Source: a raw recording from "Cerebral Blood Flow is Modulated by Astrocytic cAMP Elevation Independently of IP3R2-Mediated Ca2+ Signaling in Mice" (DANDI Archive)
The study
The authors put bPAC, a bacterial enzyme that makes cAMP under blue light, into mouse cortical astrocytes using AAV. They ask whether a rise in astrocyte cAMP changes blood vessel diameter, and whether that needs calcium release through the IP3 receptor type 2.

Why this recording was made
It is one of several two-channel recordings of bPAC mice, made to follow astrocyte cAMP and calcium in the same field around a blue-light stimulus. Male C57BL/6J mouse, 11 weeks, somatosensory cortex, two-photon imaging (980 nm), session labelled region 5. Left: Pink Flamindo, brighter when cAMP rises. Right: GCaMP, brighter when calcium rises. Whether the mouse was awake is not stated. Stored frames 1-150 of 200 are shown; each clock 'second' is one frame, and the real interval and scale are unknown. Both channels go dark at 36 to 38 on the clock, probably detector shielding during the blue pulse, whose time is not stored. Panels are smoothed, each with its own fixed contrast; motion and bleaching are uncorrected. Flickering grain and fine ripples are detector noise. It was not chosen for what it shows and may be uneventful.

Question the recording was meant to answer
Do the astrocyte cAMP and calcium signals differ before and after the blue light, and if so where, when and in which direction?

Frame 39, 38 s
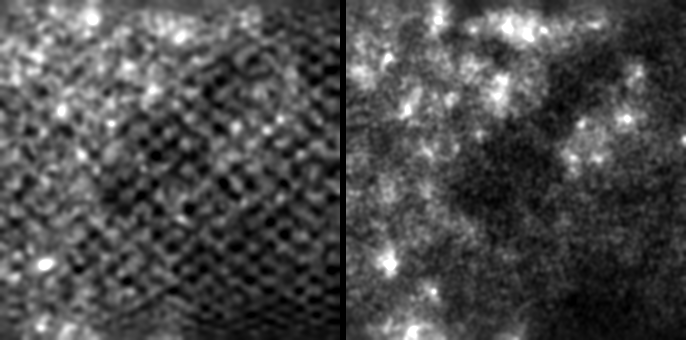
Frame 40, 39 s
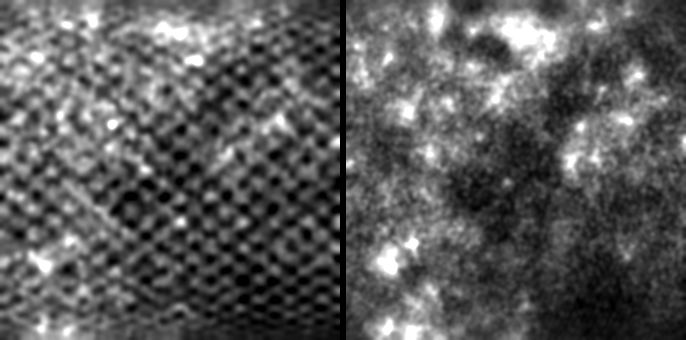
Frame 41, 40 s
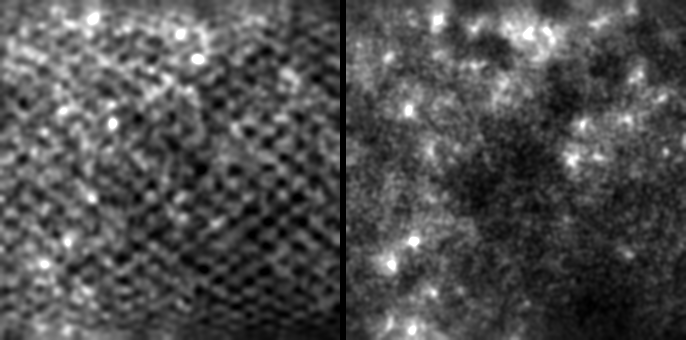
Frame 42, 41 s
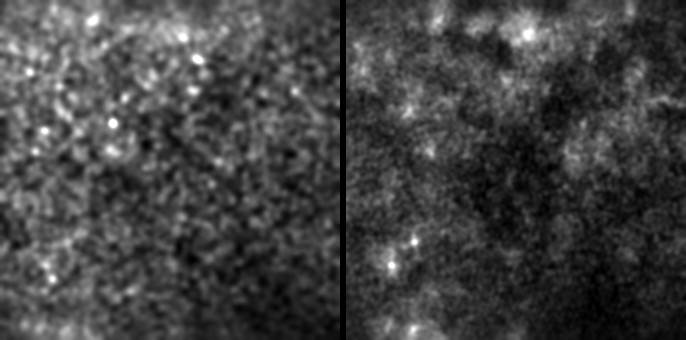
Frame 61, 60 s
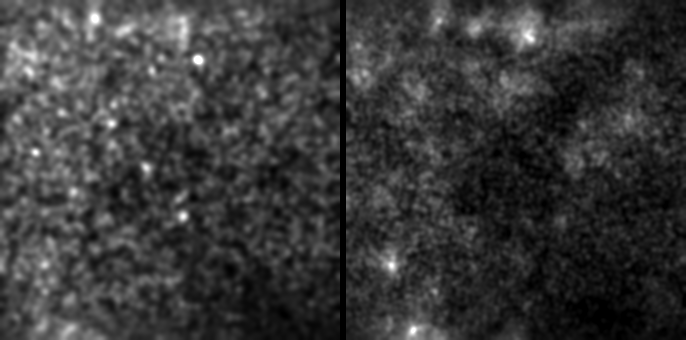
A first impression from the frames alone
Pink Flamindo excess outlasts the calcium transient. Frames and note measurements: Pink Flamindo is about 19% up at 41 s and about 8% up from 43 to 54 s while GCaMP is only about 5% up, then is level from 65 s. The constant leak that explains the 39 s peak would give under 1% in the tail. Inference: cAMP may stay raised after calcium has cleared, so calcium could respond to the onset of cAMP rather than its level, or IP3R2 release could inactivate. Lasting photoconversion of the red sensor, or slow drift of the 5 to 7% size seen late in the movie, could look the same.

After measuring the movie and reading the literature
CAMP sensor stays slightly bright after calcium falls
In four of five recordings the astrocyte cAMP sensor stayed a few percent bright for about 6 to 17 frames after the blue-light pulse, when most of the calcium flash had gone; slow cAMP clearance is the likeliest cause, but there is no control that rules out an effect of light on the sensor itself.

No recording here lacks bPAC or blue light, none carries the cAMP sensor alone, and the frame interval is unknown. So a sensor signal can be measured, but calling it cAMP remains an inference.

bPAC makes cAMP in blue light, which phosphodiesterases then clear. The question is whether Pink Flamindo stays up after calcium has come down. The first reader's numbers hold: Pink Flamindo is 39.5% up at 39 s, 19.3% at 41 s, about 8% over 45-54 s and level from about 65 s, while GCaMP goes from 146% to about 5%.

The field mean, however, is weak evidence. Most of this tail is a nearly uniform shift of one raw count, present in the dimmest tissue too, and the channel drifts up later by almost as much. Only two of four comparison movies show a positive tail by field mean.

The difference between bright and dim tissue cannot be made by a uniform offset. With GCaMP leak subtracted, it is 5-6% up at 6-17 frames after the pulse; its contrast against baseline and later frames is 8.2%, beyond later windows. It survives independent choice of tissue, medians, no unmixing and leak values up to 0.3; the spatial bootstrap interval is 5.5-10.7%. It is clear in 4 of 5 movies, from two animals; the fifth drifts too much. Resizing, smoothing and contrast settings act equally on all frames and could not make it.

GCaMP is not always back to baseline. Over the same frames it is 0.4% here, but 3.7% and 6.9% in two other movies, against 7.5% and 8.8% for Pink Flamindo. In the second animal the early excess is only 1.8%. The five-movie mean at 6-10 frames is 5.7-6.7% against 0.8%. So calcium has mostly, not wholly, cleared.

Slow cAMP clearance is the plainest reading. bPAC currents in neurons halve in about 10 s, and the nearest opened paper already shows cAMP outlasting calcium in cortical astrocytes with the same sensors, under noradrenergic stimulation. What is left as new is only the use of direct synthesis. The main rival is a light effect on the mApple-based sensor. A related sensor is photoactivated by blue light for about a second; Pink Flamindo alone responded little in HeLa cells. My measure cannot separate this from cAMP, since both would brighten labelled tissue.

That calcium answers the onset of cAMP, or that IP3R2 inactivates, is untested. Even the order of the two signals depends on the leak value assumed. The source paper (PMC12260423) was not readable; that it plots such traces is presumed.

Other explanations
(a) Blue-light photoconversion or photoactivation of the mApple-based sensor: about 25%. For: PF is built on mApple; mApple-based R-GECO1 is strongly photoactivated at 488 nm; no sensor-only control here. Against: R-GECO1's activated state decays with half-lives of 0.56-0.94 s; PF-only HeLa cells responded little. A multiplicative gain in labelled tissue is what this rival also predicts, so my contrast does not separate it from cAMP.
(b) Offset drift or detector recovery: probably explains much of the field-mean tail in the main movie; as cause of the structured part about 10%.
(c) GCaMP leak: real (k 0.09-0.11 from local calcium events; 0.18 if all of the peak is leak), half or more of the 39 s peak, but 0.15-0.3 of 1.5 counts in the tail; subtraction does not remove the structured tail at any k tried. Under 5%.
(d) Blood volume, focus or movement: about 5%. In-plane shift at most 0.6 px in the tail; axial focus and colour-dependent blood absorption not measured.

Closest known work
Nearest: PMC6981284 (opened). Mouse cortical astrocytes in vivo, PF and GCaMP together; cAMP slower and longer than calcium (118.5 against 66.3 s). Same sensors, cell type and ordering; there noradrenaline drove cAMP by beta and calcium by alpha-1 receptors. Left as new: only that a similar ordering follows bPAC, which makes cAMP directly.
PMC8522238 (opened): bPAC flash, cAMP-gated current half-decay about 10 s; neurons, no astrocyte calcium.
PMC5544736 (opened): PF with bPAC in HeLa cells, little light effect in PF-only cells.
PMC3586699 (opened): blue-light photoactivation of an mApple-based red calcium sensor.
PMC13360413 (opened): bPAC-F198Y with red Epac sensors in HEK cells, reversible cAMP.
PMC13355343 (opened): noradrenergic cAMP/calcium crosstalk in olfactory bulb astrocytes; no bPAC in passages read.
PMC12554215 (opened): DdPAC in cortical astrocytes; no joint time course in passages read.
PMC10487464 (opened): same group, optical Gq calcium and blood flow; no cAMP in passages read.

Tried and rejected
Display clipping in the tail. In-plane motion. GCaMP leak as whole cause. Field mean as sufficient evidence (late drift, two movies without a positive tail). A purely multiplicative tail in the main movie (constant term dominates). Selection of bright blocks on baseline frames as the cause (independent selection gives the same). Puncta as the cause (block medians). Projection, averaging or excerpting: no projection is involved; the 512-to-340 resize, 3 px and 2 px smoothing and 8-bit contrast act alike on all frames and cannot make a time-locked gain; brightest pixels clip at the peak (about 1.5% of GCaMP pixels at 39 s), which affects the peak and leak estimate, not the tail. Frames 151-200 were not available, so later drift is unseen. 16130345's step at frame 17 is unexplained. Ten searches did not return the source paper.

